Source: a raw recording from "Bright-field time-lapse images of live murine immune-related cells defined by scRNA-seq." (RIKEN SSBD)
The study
The depositors filmed single live mouse cells in bright field, then isolated each with an automated cell picker and assigned its type by single-cell RNA sequencing. One set covers three cell lines (T cell, leukemia, hematopoietic progenitor); another covers primary blood CD4+ T, CD8+ T and B cells.

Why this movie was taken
It is one recording of many in a collection pairing live images with sequencing-defined cell type; it was not chosen for a particular event. The cell was assigned to the leukemia line; the three lines were imaged as a mixture (inferred from the file name). Greyscale transmitted light, Nikon Ti2-E, 20x objective, one focal plane, no fluorescent marker; brightness is optical contrast and depends on focus. 30 frames, 1 min apart, 0 to 29 min. The field is a 32 x 32 µm crop, enlarged 4x from 100 x 100 pixels (0.08 µm per pixel as shown), with fixed contrast and no frames dropped or averaged. The crop appears re-centred on the cell in each frame (inferred), so travel across the dish cannot be read from position. No treatment, stimulus or control is recorded; medium, temperature and substrate are unknown.

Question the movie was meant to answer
What do the shape, outline and internal texture of this live, unlabelled cell look like over 29 min, and do they change?

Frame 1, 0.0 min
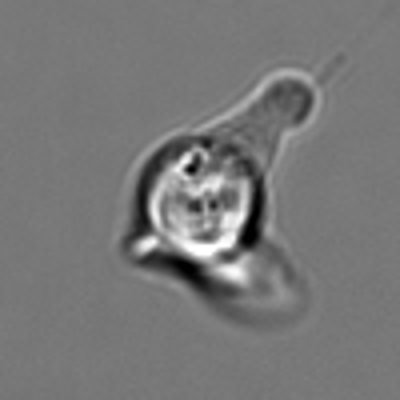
The subject is a single live mouse leukemia cell, a white-cell line later identified by its RNA. Blood-lineage cells like this usually have a large nucleus in a thin rim of cytoplasm, bounded by a membrane and an actin-myosin cortex. In related cells, actin polymerization pushes out flat sheets and spikes, while myosin contraction rounds the body, retracts the rear or drives blebs. The movie asks whether shape and internal texture hold or remodel over 29 min without a recorded stimulus. Travel cannot be judged if the crop follows the cell.

The cell is already strongly asymmetric, so its cortex is not behaving as in a simple round suspended cell. A refractile body roughly 10 µm across carries a broad, thin arm ending in a rounded, granule-poor knob, with a fine thread beyond it. That thread is probably a filopodium or a retraction fibre, which would imply adhesion. On the opposite side a smooth, fainter lobe and a small pointed corner extend, perhaps at another height. One frame cannot say which end leads. The mottled interior probably combines nucleus and organelles, and the dark spot with a bright rim near the arm's base may be a vacuole or a dense granule. The mostly continuous outline gives no clear sign of death.

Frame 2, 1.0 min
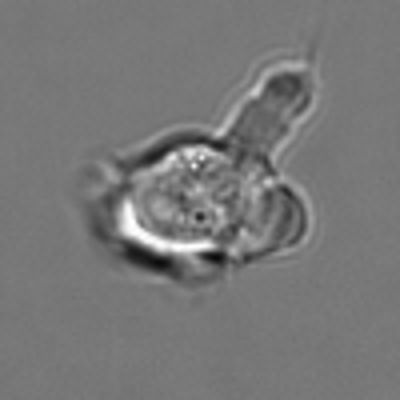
The cell has remodelled its cortex and moved within a minute, so its asymmetry is actively changing. Against the faint background texture, assumed fixed, the arm's knob has shifted about 6-7 µm, broadly toward the body's side. The compact body has broadened into an oval, and a smooth, rounded lobe about 5 µm across now bulges from the flank beside the arm's base. Its clear, curved edge would fit a bleb, where myosin-driven pressure pushes membrane off the cortex, but an actin-driven protrusion is also possible. The broad lobe seen earlier opposite the arm is gone from that position; it may have been retracted, or have shifted around the flank to become this one. Smaller, blurred bulges now occupy the far side.

The arm persists at similar length but is more parallel-sided, so it is probably more stable than the lobes. Its thread has swung as it should if its far end stayed put while the knob moved, which favours a retraction fibre over a swinging filopodium. Granules are now sharper inside a less refractile body, consistent with flattening or a height change; the earlier vacuole-like spot cannot be followed.

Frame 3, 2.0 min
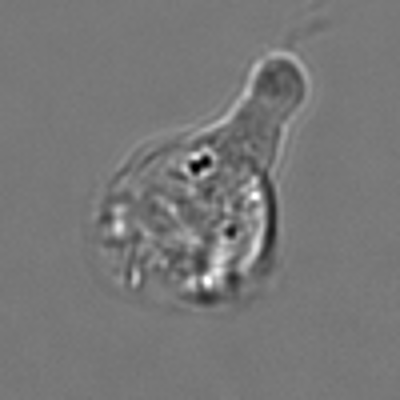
The cell has spread its body and simplified its outline within a minute, taking on a tapered shape with one broad end and one narrow one. The body is now about 14 µm across, and the thick refractile rim opposite the arm has given way to a faint, thin margin with short bright ridges inside it. Those ridges are probably membrane folds or ruffles, so actin-driven spreading is likely, though a height change could contribute. The flank lobe has gone, either retracted like a bleb or absorbed by the spreading body.

The arm persists but now widens smoothly into the body and keeps its rounded knob, with faint threads beyond it. This resembles the uropod, or rear, of migrating leukocytes, which would make the threads retraction fibres. Against the background texture the knob has followed the body by about 2 µm, as a rear would, although one small step is weak evidence. Near the arm's base, a pair of bright granules has probably become the dark, bright-rimmed pair, a contrast reversal that fits a changed height rather than changed contents.

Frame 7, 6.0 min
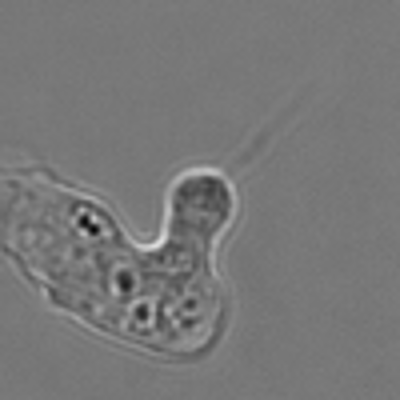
The cell has changed the direction in which it protrudes, and its contents and rear have followed. Until 4 min the far end kept folding and ruffling in place while the knob moved only 1-2 µm per minute. By 5 min a thin, flat lobe spread sideways from the body, and by 6 min this had become a broad arm running beyond the crop. The paired granules moved into it, so cytoplasm is flowing in, which a passing membrane ruffle would not explain. Actin polymerization probably opened the new front while myosin contraction emptied the old one, now a smooth, rounded margin without ruffles. The flatter cell also shows its vacuole- or granule-like bodies more clearly.

The knobbed arm kept its shape through this bend of the cell axis, but it did not stay put: against the background it was drawn about 7 µm and then nearly 4 µm away from its thread's far end. Its thread grew straighter and longer over the same minutes, to roughly 10 µm. This strengthens the reading of a uropod drawing out a retraction fibre, although a growing filopodium remains possible. The paired granules were bright again at 3 min and dark by 5 min, supporting height changes over altered contents.

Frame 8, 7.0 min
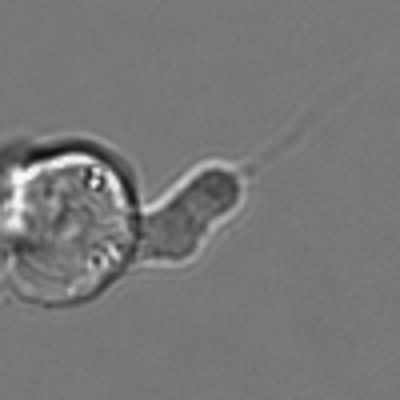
The cell has pulled its spread body together within a minute, shifting most of its contents along the new axis. The flat arm and the bend have become a thick ball roughly 13 µm across with a strongly refractile rim. The vacuole- or granule-like bodies from the bend have left it and probably now lie inside the ball near the arm's base. The old front survives only as a blunt shoulder on a tail nearly free of granules. This fits myosin contraction squeezing cytoplasm forward while the body partly loosens its adhesion. Mitotic rounding is less likely because the tail persists.

The knob narrowed and swung into line with the body, and its thread now reaches about 12-13 µm along the same axis. Against the background the knob advanced nearly 4 µm toward the body, so the thread lengthened behind a moving tail, as expected of a uropod trailing a retraction fibre. The granule pair is bright again, as expected if the body thickened and rose. Bright, blurred folds at the side opposite the tail may be ruffles or blebs, but the crop cuts off that edge.

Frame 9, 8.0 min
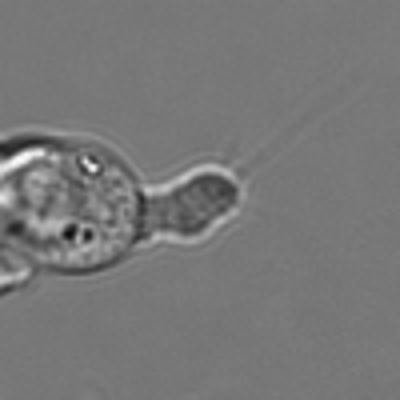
The cell is relaxing from its compact ball into a longer shape, with the body tapering smoothly into the tail. The body narrowed from about 13 to 11 µm across, and its refractile rim faded on the tail side. That end has therefore probably thinned, revealing fine granules beside the neck. At the opposite end a bright-edged flap now projects, set off by a notch. It is probably a new actin-driven lamella or ruffle, although the crop cuts it off and a neighbouring cell is possible.

Two dark vacuole-like bodies lie about 2 µm farther from the neck, consistent with cytoplasm moving toward that presumed front. The bright granule pair kept its place on the other flank. Because bright and dark pairs coexist, the earlier contrast reversals may partly have confused two pairs.

The tail's shoulder has smoothed, while its knob and thread persist, which favours a lasting uropod with a retraction fibre. The knob moved only about 1 µm against the background, so the cell reshaped more than it travelled.

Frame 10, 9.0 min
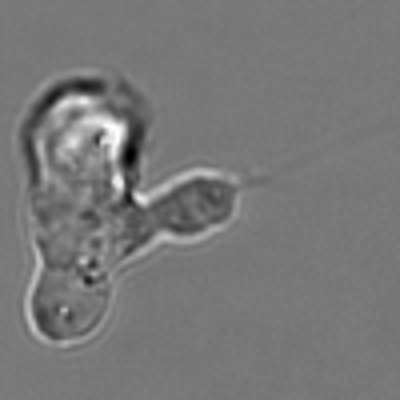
The cell has thrown its body out across the tail's axis while its rear kept moving forward. Against the background the knob advanced about 6-7 µm toward the body within the minute, and the mass in front of it spread sideways into two lobes extending in roughly opposite directions over about 21 µm. One is thick and strongly refractile, with blurred folds, so it probably stands higher. The other is smooth, about 6 µm wide and granule-poor, probably a thin pseudopod or an expanding bleb. Dark granules at its base and a small bright one inside suggest cytoplasm is entering it. The earlier flap may have grown into this lobe, and the continuous outline makes a neighbouring cell less likely.

Competing actin-rich fronts, with contraction drawing in the rear, would explain a front that splits while the cell advances, but it is unclear which lobe will win.

The sharp neck has opened into a broad, granular junction, so body and tail now merge more freely. The knob persists, and its thread has swung to a shallower angle, which still fits a uropod with a retraction fibre.

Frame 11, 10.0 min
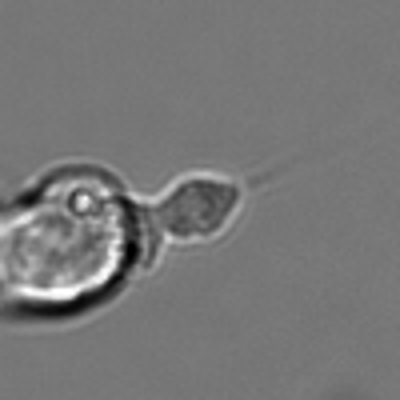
The cell has contracted again, and neither of the competing lobes won. Both have been drawn into a thick, strongly refractile body about 12 µm across, roughly in line with the tail, where the lobes had spanned about 21 µm. Loss of both within a minute fits whole-cortex myosin contraction plus loosened adhesion. The body runs past the crop, so a new front there cannot be excluded. With the similar rounding at 7 min, this suggests alternating spreading and contraction, though two rounds do not establish a rhythm.

The smaller bulge on the body's flank may be a remnant lobe or a bleb. It overlies a bright, dark-ringed body about 2 µm wide, probably a vacuole or large granule. Fine scallops along the inner rim may be membrane wrinkled as the surface shrank.

The broad junction has emptied to a narrow neck beside a thin membrane flange, probably still adherent. The knob has become shorter and more pointed and has advanced about 4 µm against the background, while its thread, now seemingly double, persists. This supports a trailing uropod held back by thin attachments rather than one fixed in place.

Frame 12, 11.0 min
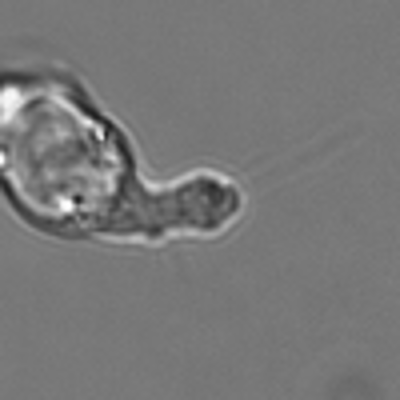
The cell has swung its body around the persistent tail and begun to relax from the contraction at 10 min. The body now sits to the other side of the tail's line, several micrometres from its earlier place relative to the knob, while the knob and its faint double thread, still about 11 µm long, hold nearly the same direction. That fits an anchored uropod acting as a pivot, although unseen protrusion beyond the crop probably pulled the body around.

The narrow neck has refilled into a continuous granular stalk at least 3 µm wide, so cytoplasm has re-entered the tail. The thinner, less refractile rim on the tail side fits lower cortical tension and a flatter cell. The flange has probably merged into the stalk, perhaps leaving its small dark knot. The flank bulge is gone, and its dark-ringed body cannot be matched to the bright-and-dark pair now near the tail base.

Relaxation after a second compact phase supports repeated shape switching, but not a fixed rhythm.

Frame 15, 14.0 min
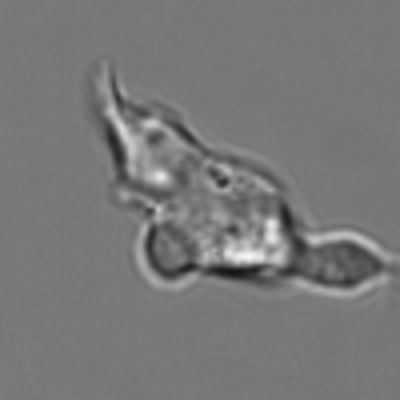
The cell has made its fastest advance so far while passing through another, milder cycle of spreading and contraction. Against the background texture, assumed fixed, the knob moved about 4 µm by 12 min, about 14 µm in the next minute and about 5 µm by 14 min, mostly toward the body, so the tail is the rear of a migrating cell. At 12 min the body was flat, with a weak rim, sharp granules and one dark granule in the tail base. By 13 min it had thickened, and a distinct boundary separated it from a granule-poor tail, so contraction probably pulled the rear forward and cytoplasm back into the body. The paired body on the flank went from dark to bright-centred and back to dark, again fitting changes in height.

At 14 min the end opposite the tail carries a tapering blade, a short irregular spike and a smooth lobe about 4 µm wide, competing protrusions at the leading side. The blade is probably an actin-rich ruffle lifted off the dish. The clear, round lobe looks more like a bleb, although it could be a thin pseudopod. Some may have formed earlier outside the crop.

The thread swung into line with the tail over these minutes and the knob tapered toward it, as expected if the moving cell pulled a retraction fibre taut.

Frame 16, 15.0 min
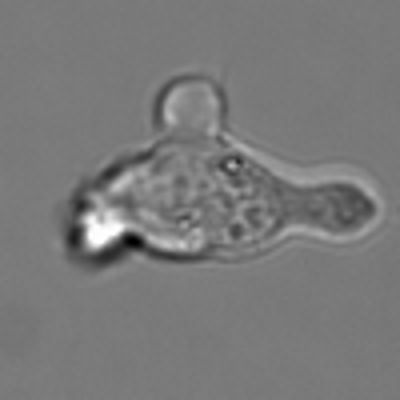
The cell has replaced its competing protrusions within a minute, and its cortex has given way on the opposite flank. A nearly spherical, granule-free lobe about 5 µm across now rises from the flank near the paired body. Its round shape, clear contents and sharp junction with the body fit a bleb better than an actin-built pseudopod: pressure from myosin contraction probably pushed membrane off a weakened cortex. Its contrast is opposite to that of the previous smooth lobe, so it probably lies at another height.

That lobe, the blade and the spike are gone, retracted or folded into the thick, very refractile mass now at the end opposite the tail. The tail side has flattened, showing several dark, vacuole-like bodies, while the neck is about 4 µm wide, probably letting cytoplasm back into the tail.

Against the background the rear advanced about 5 µm along the tail's axis, so the cell kept migrating while it blebbed from the side. The knob is now blunt. Its thread cannot be followed, because less than 2 µm beyond the tip is in view, so its absence says nothing about whether the fibre was released.

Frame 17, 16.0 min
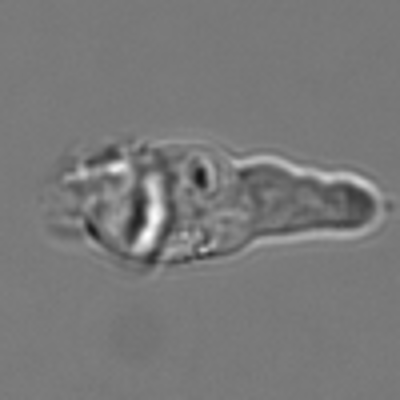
The cell has withdrawn its flank bleb and driven itself forward along one axis. Against the background the tail moved about 9-10 µm toward the body within the minute. The roughly 5 µm lobe vanished over the same time and left a smooth margin. In other cells, blebs retract over 1-2 min when an actin-myosin cortex rebuilds beneath the detached membrane [PMC4632591], so this supports the bleb reading.

The refractile mass opposite the tail has given way to a thinner-looking cap. A bright ridge about 7 µm long crosses the cell at the cap's base, and blurred spikes project from its far end. The ridge is probably a ruffle or fold on the upper surface, although a contractile constriction is possible. The cap lies on the side toward which the cell is moving, so it is probably the leading edge.

The tail has lengthened and broadened to about 5 µm at its base, so cytoplasm has probably continued flowing into it. Its scalloped flank suggests slack or unevenly anchored membrane. The crop ends just past the tip, where a speck may lie on the thread. The paired body again looks dark, consistent with changed height.

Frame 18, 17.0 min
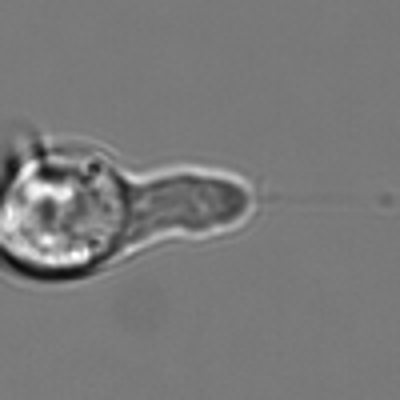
The cell has contracted into a compact body again and advanced, drawing its uropod away from an anchored point. The speck just beyond the tail tip at 16 min now lies about 10 µm away, joined to the tip by a faint, straight thread. Against the background the tail moved 10-11 µm along its own axis, while the speck moved only about 2 µm. This is real travel if the background is fixed, and its speed is within the range of fast leukocytes. A thread that appears between a nearly stationary speck and a receding tip strongly favours a retraction fibre over a growing filopodium.

The cap and cross-ridge have been drawn into a roughly 10 µm, strongly refractile body, consistent with myosin contraction pulling the rear up behind the front. The tail stays broad and about 10 µm long, so the cell moved without absorbing it. Blurred folds at the far flank may be a new ruffle, but the crop cuts them off.

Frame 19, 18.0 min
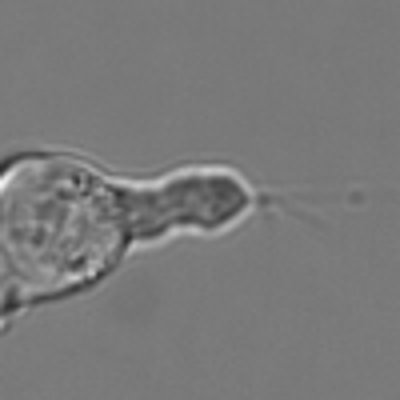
The cell has relaxed from its contraction and paused. Against the background its tail moved less than 1 µm, after 10-11 µm in the previous minute. The body spread again, the same alternation seen earlier. The thick refractile rim has mostly gone and fine granules are resolved across a body now nearly 12 µm wide, as expected if cortical tension fell and the cell flattened. The sharp body-tail boundary has partly dissolved, so contents probably mix again at the neck. The folds on one flank have disappeared, while a small pointed fold appears on the other; protrusion has probably switched sides, although the crop hides much of that end.

The tail kept its length of roughly 8-10 µm but tapered to a point, and a second thread about 5 µm long now diverges from it, suggesting more than one attachment. The speck on the first thread came about 2 µm closer to a nearly stationary tip. The thread seems to continue faintly beyond it, so the speck is probably a bead on the fibre rather than its anchored end. It may be sliding, or the fibre may be recoiling.

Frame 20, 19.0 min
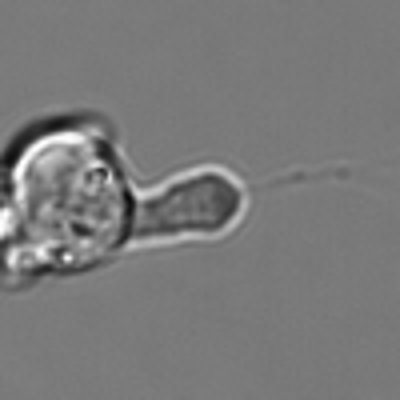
The cell has contracted and moved on again, so the spread, paused state at 18 min lasted only about a minute. Its body has drawn in to roughly 9 by 11 µm with a thick refractile rim, and bright blurred folds are gathered at the side away from the tail, as expected if myosin tension rounded and raised it. Against the background the tail advanced about 8 µm, now obliquely, toward the flank where the folds lie. A sharp boundary crosses the neck, and the tail is smooth and granule-poor, so its exchange with the body is probably restricted once more. The paired body on the flank regained a bright ring around its dark centre, again fitting a height change.

The uropod stayed about 9 µm long, but its pointed tip became a blunt knob, which suggests less pull from the thread. The thread now curves, carries two small swellings and forks faintly toward the crop edge, over 9 µm or more. A slack, beaded fibre behind a tail that has just moved away suggests that some distant attachment let go. The second thread seen at 18 min may be one branch, but filopodia remain possible.

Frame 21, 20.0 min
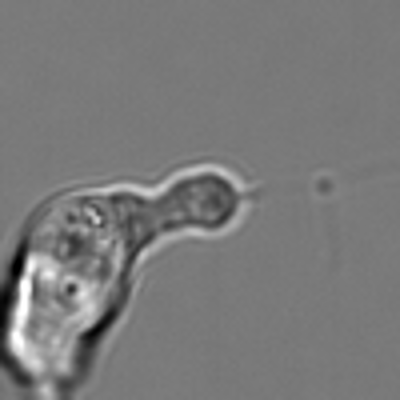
The cell has released its contraction by extending along a new axis, bending sharply away from the tail. The rounded body is now about 17 µm long and 8 µm wide. It points toward the flank where folds gathered at 19 min, so those ruffles were probably the start of this protrusion. Its far half remains thick and refractile and narrows to a small bright process at the crop edge, possibly the leading tip. The half near the tail has flattened.

The sharp neck boundary has dissolved and granular cytoplasm reaches the tail base, suggesting exchange has resumed. The paired body there is bright again, consistent with another height change.

The uropod kept its direction but not its place: against the background it moved about 4 µm back toward its thread, the first clear reversal. An elastic pull from the remaining attachments, felt once the forward contraction relaxed, would explain this, though the turning body may have pushed it. Its knob rounded to about 4-5 µm beyond a pinched neck. The two thread swellings have given way to one speck, from which faint strands run in two directions. This favours a branched, beaded retraction fibre, though filopodia remain possible.

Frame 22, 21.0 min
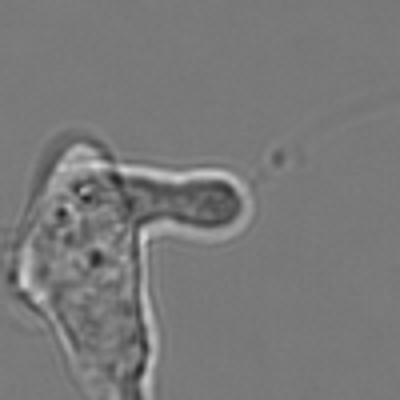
The cell has carried its body further along the new axis and flattened it, so the bend at 20 min has grown into a longer extension. The thick refractile rim is mostly gone and granules are resolved throughout. The body now runs over 20 µm at nearly a right angle to the tail, and still spans about 5 µm where it leaves the crop. The small process at the crop edge was therefore probably an early part of this arm. Actin-driven protrusion with falling cortical tension would explain the change, but the leading tip is unseen. The tail is being towed: against the background it moved about 6 µm, mostly sideways to its own length and in the direction of the arm.

A small refractile cap, about 4 µm wide, has appeared on the opposite end, beside the tail base. It may be a bleb or a membrane fold. A blunt corner on the outer flank is probably a remnant of the thicker body.

The uropod's pinch has largely smoothed out, leaving a granule-poor finger about 9 µm long. Its speck now lies roughly 4 µm from the tip, down from 7 µm, on a faint curved thread. This fits a slack, beaded retraction fibre swept along by the moving tail, though a retracting filopodium remains possible.

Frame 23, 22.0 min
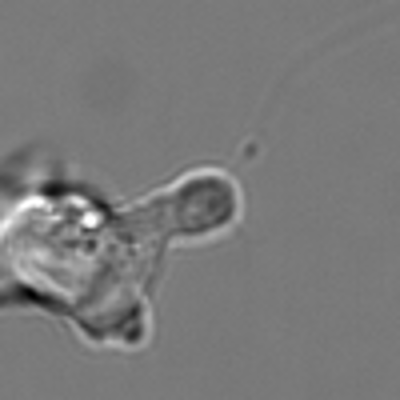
The cell has abandoned the long extension and gathered its mass back opposite the tail, so the new axis did not last. The arm has shrunk within a minute to a blunt, two-cornered stub about 5 µm wide. The main body is now a thick, strongly refractile mass about 9 µm across that runs out of the crop, with blurred folds above it. Against the background the tail moved another 6 µm along the former arm's direction, and the stub sits about where the arm had left the view, so the rest of the cell has partly caught up with a held arm. Myosin contraction probably emptied the arm while a competing front, possibly grown from the cap seen at 21 min, took in its contents; that front's tip is unseen.

Between stub and tail, the cell has left a thin granular web with a faint, concave edge. Such edges typically form where membrane is stretched between adhesions, so both ends are probably still attached.

Cytoplasm collects in the uropod's rounded knob. Its speck is now within about 3 µm and has travelled along with the tail, so it is not fixed to the dish; the curved thread behind it still looks slack. The paired body probably became the single bright spot, again consistent with a height change.

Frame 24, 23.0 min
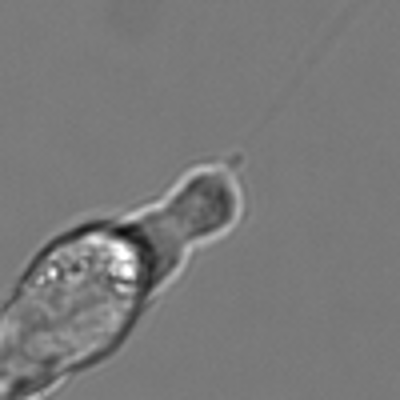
The cell has resolved its bend by withdrawing the emptied side arm and straightening onto one axis. The two-cornered stub and thin web are gone, leaving a small skirt beside the neck, so the stub's presumed adhesion probably let go while contraction drew its membrane in. The smooth, refractile body is about 9 µm wide and runs at least 16 µm to the crop edge, where it narrows. This fits polarized elongation toward an unseen front rather than another rounding. Bright granules crowd behind a more even interior, perhaps the nucleus, and a sharp boundary separates them from the granule-poor uropod.

The uropod's thread has straightened over at least 15 µm, suggesting renewed tension from a distant anchor. Its speck now touches the knob after moving with the tail, so simple slack recoil fits less well than a bead sliding along an anchored fibre into the uropod. The cell moved about 6 µm away from the background smudge. That smudge has kept step with the finer background texture, so this is probably real forward travel rather than drift of the smudge.

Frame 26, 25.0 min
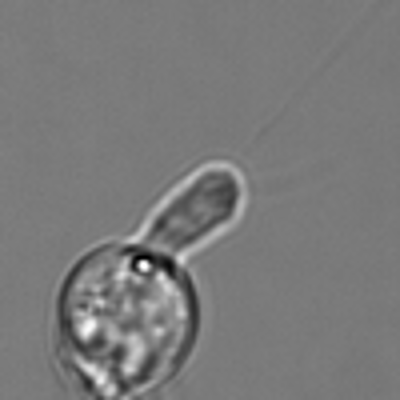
The cell has advanced in a burst and then stopped, running through another spread-and-contract cycle. By 24 min its tail had moved about 12 µm along its own axis against the background. The body was flat, with a weak rim and sharp granules, its neck open to a granular tail, while a ridge and bright folds marked the leading end, probably ruffling membrane. By 25 min the tail had moved less than 1 µm more, and the body had rounded to about 11-12 µm with a thick refractile rim and a sharp neck boundary. This fits myosin contraction restricting exchange with the uropod again, and the folds still gathered opposite suggest continuing protrusion.

The uropod lost its pinch and became an even finger about 9 µm long. Its speck is gone by 24 min, consistent with a bead absorbed into the tip. The straight thread stayed on nearly the same line of the dish while the tail slid along it, as expected of an anchored retraction fibre. Faint short strands diverge from the knob beside it, suggesting more than one attachment.

The dark-ringed granule stayed bright in both the flat and the round body, so cell thickness alone does not set its contrast, as earlier notes implied.

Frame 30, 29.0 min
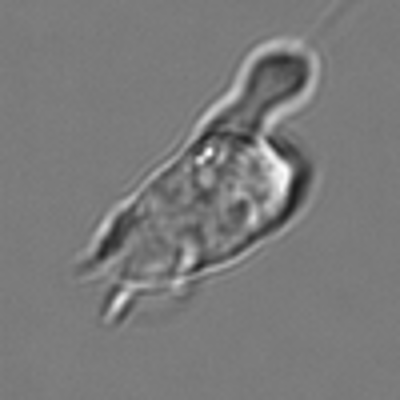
The cell has cycled again almost in place, then moved off, ending as a polarized, elongated body with a ragged leading end opposite its uropod. Against the background the tail crept only about 2 µm or less per minute until 28 min, then advanced about 6 µm. The cell flattened by 26 min, its granules reaching the neck, then the neck boundary sharpened again by 27 min. By 28 min the body had swung into a straight-sided column. At 29 min it lies nearly in line with the tail, tapering over about 15 µm to two blurred, blade-like projections, one about 3 µm long. These are probably actin-rich ruffles or spikes at the front, though retracting folds are possible. A refractile bulge beside the neck may be a bleb or contracted membrane.

The neck boundary persists while the body is spread or elongated, so it need not mean that contraction is sealing off the uropod, as earlier notes proposed.

The uropod regained its pinch and knob by 26 min. It kept its straight thread, still on about the same line of the dish, while the fainter diverging strands disappeared, probably released or out of focus. Over 29 min, body and texture remodelled almost every minute, while this tail remained the most stable structure and trailed behind a net advance of roughly 100 µm.

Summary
This leukemia cell migrated behind a repeatedly remodelled body while keeping one persistent tail. The tail, granule-poor and often knobbed, resembles a leukocyte uropod, and its thread is probably a retraction fibre. The crop follows the cell, often its tail, but the faint background texture reveals its motion. If that background is fixed, the tail ended roughly 100 µm from its start (net about 3.5 µm/min), usually moving toward the body. It advanced in bursts of 9-14 µm within a minute (12-13, 15-17 and 23-24 min), with near-stops (17-18 and 24-25 min) and one recoil of about 4 µm (19-20 min). Meanwhile the body spread at 2 min, bent into a new arm by 6 min and drew into a compact ball at 7 min. Two opposed lobes at 9 min were withdrawn by 10 min. A nearly spherical lobe at 15 min, probably a bleb, was gone by 16 min. The body bent away from the tail at 20-21 min, straightened by 23 min, and ended elongated with a ragged end at 29 min. Actin-driven protrusion and myosin contraction would explain this, as in other leukocytes, but neither was labelled. Individual protrusions were short-lived, yet the rear stayed the rear.

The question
The movie answers partly: shape, outline and texture clearly change, often within one minute, but the causes are not shown. The cell is tapered at 8 min, carries a smooth round lobe at 15 min, bends sharply at 20 min and is elongated at 29 min. Its outline ranges from smooth to ragged, while the tail persists in all these frames. The body's texture alternates between thick and refractile (0 min) and flatter with resolved granules and vacuole-like bodies (15 min), though height and focus contribute. The outline stays mostly continuous, without clear death or division. The crop hides many body ends. One cell cannot define its line: two others assigned to it behaved differently, one staying round and one switching between round and pointed shapes without such a tail.

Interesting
1. *Stable rear, unstable front.* The tail persisted through every change of body shape. It was nearly still while the body swung around it at 11 min, but was drawn back and then towed sideways at 20-22 min, so it trails rather than being fixed. Persistence and travel are well supported; the uropod identity is likely. Some chronic lymphocytic leukemia cells also polarize spontaneously with a uropod [PMC7010256]. Label actin, myosin and a uropod marker such as CD44 or ezrin, inhibit ROCK, and film a wider fixed field.

2. *Beaded thread.* A speck stayed within about 2 µm on the dish while the tail drew 10 µm away (16-17 min), then moved with the tail, reached the knob at 23 min and was gone by 24 min. It could be a membrane bead or migrasome-like swelling [migrasomes grow on retraction fibres, PMC5674152] being reabsorbed, or attached debris. Confidence is low. Membrane dye, TSPAN4 labelling and faster imaging could separate these.

3. *Changing neck boundary.* Granules reached the tail base at 20 min, but a sharp boundary marked the neck at 8 and 29 min. The neck may restrict organelle entry, or the edge may be optical, where a thick body meets a thin tail. Confidence is low to moderate. Track labelled organelles and nucleus in 3D, and measure soluble GFP exchange by photobleaching.

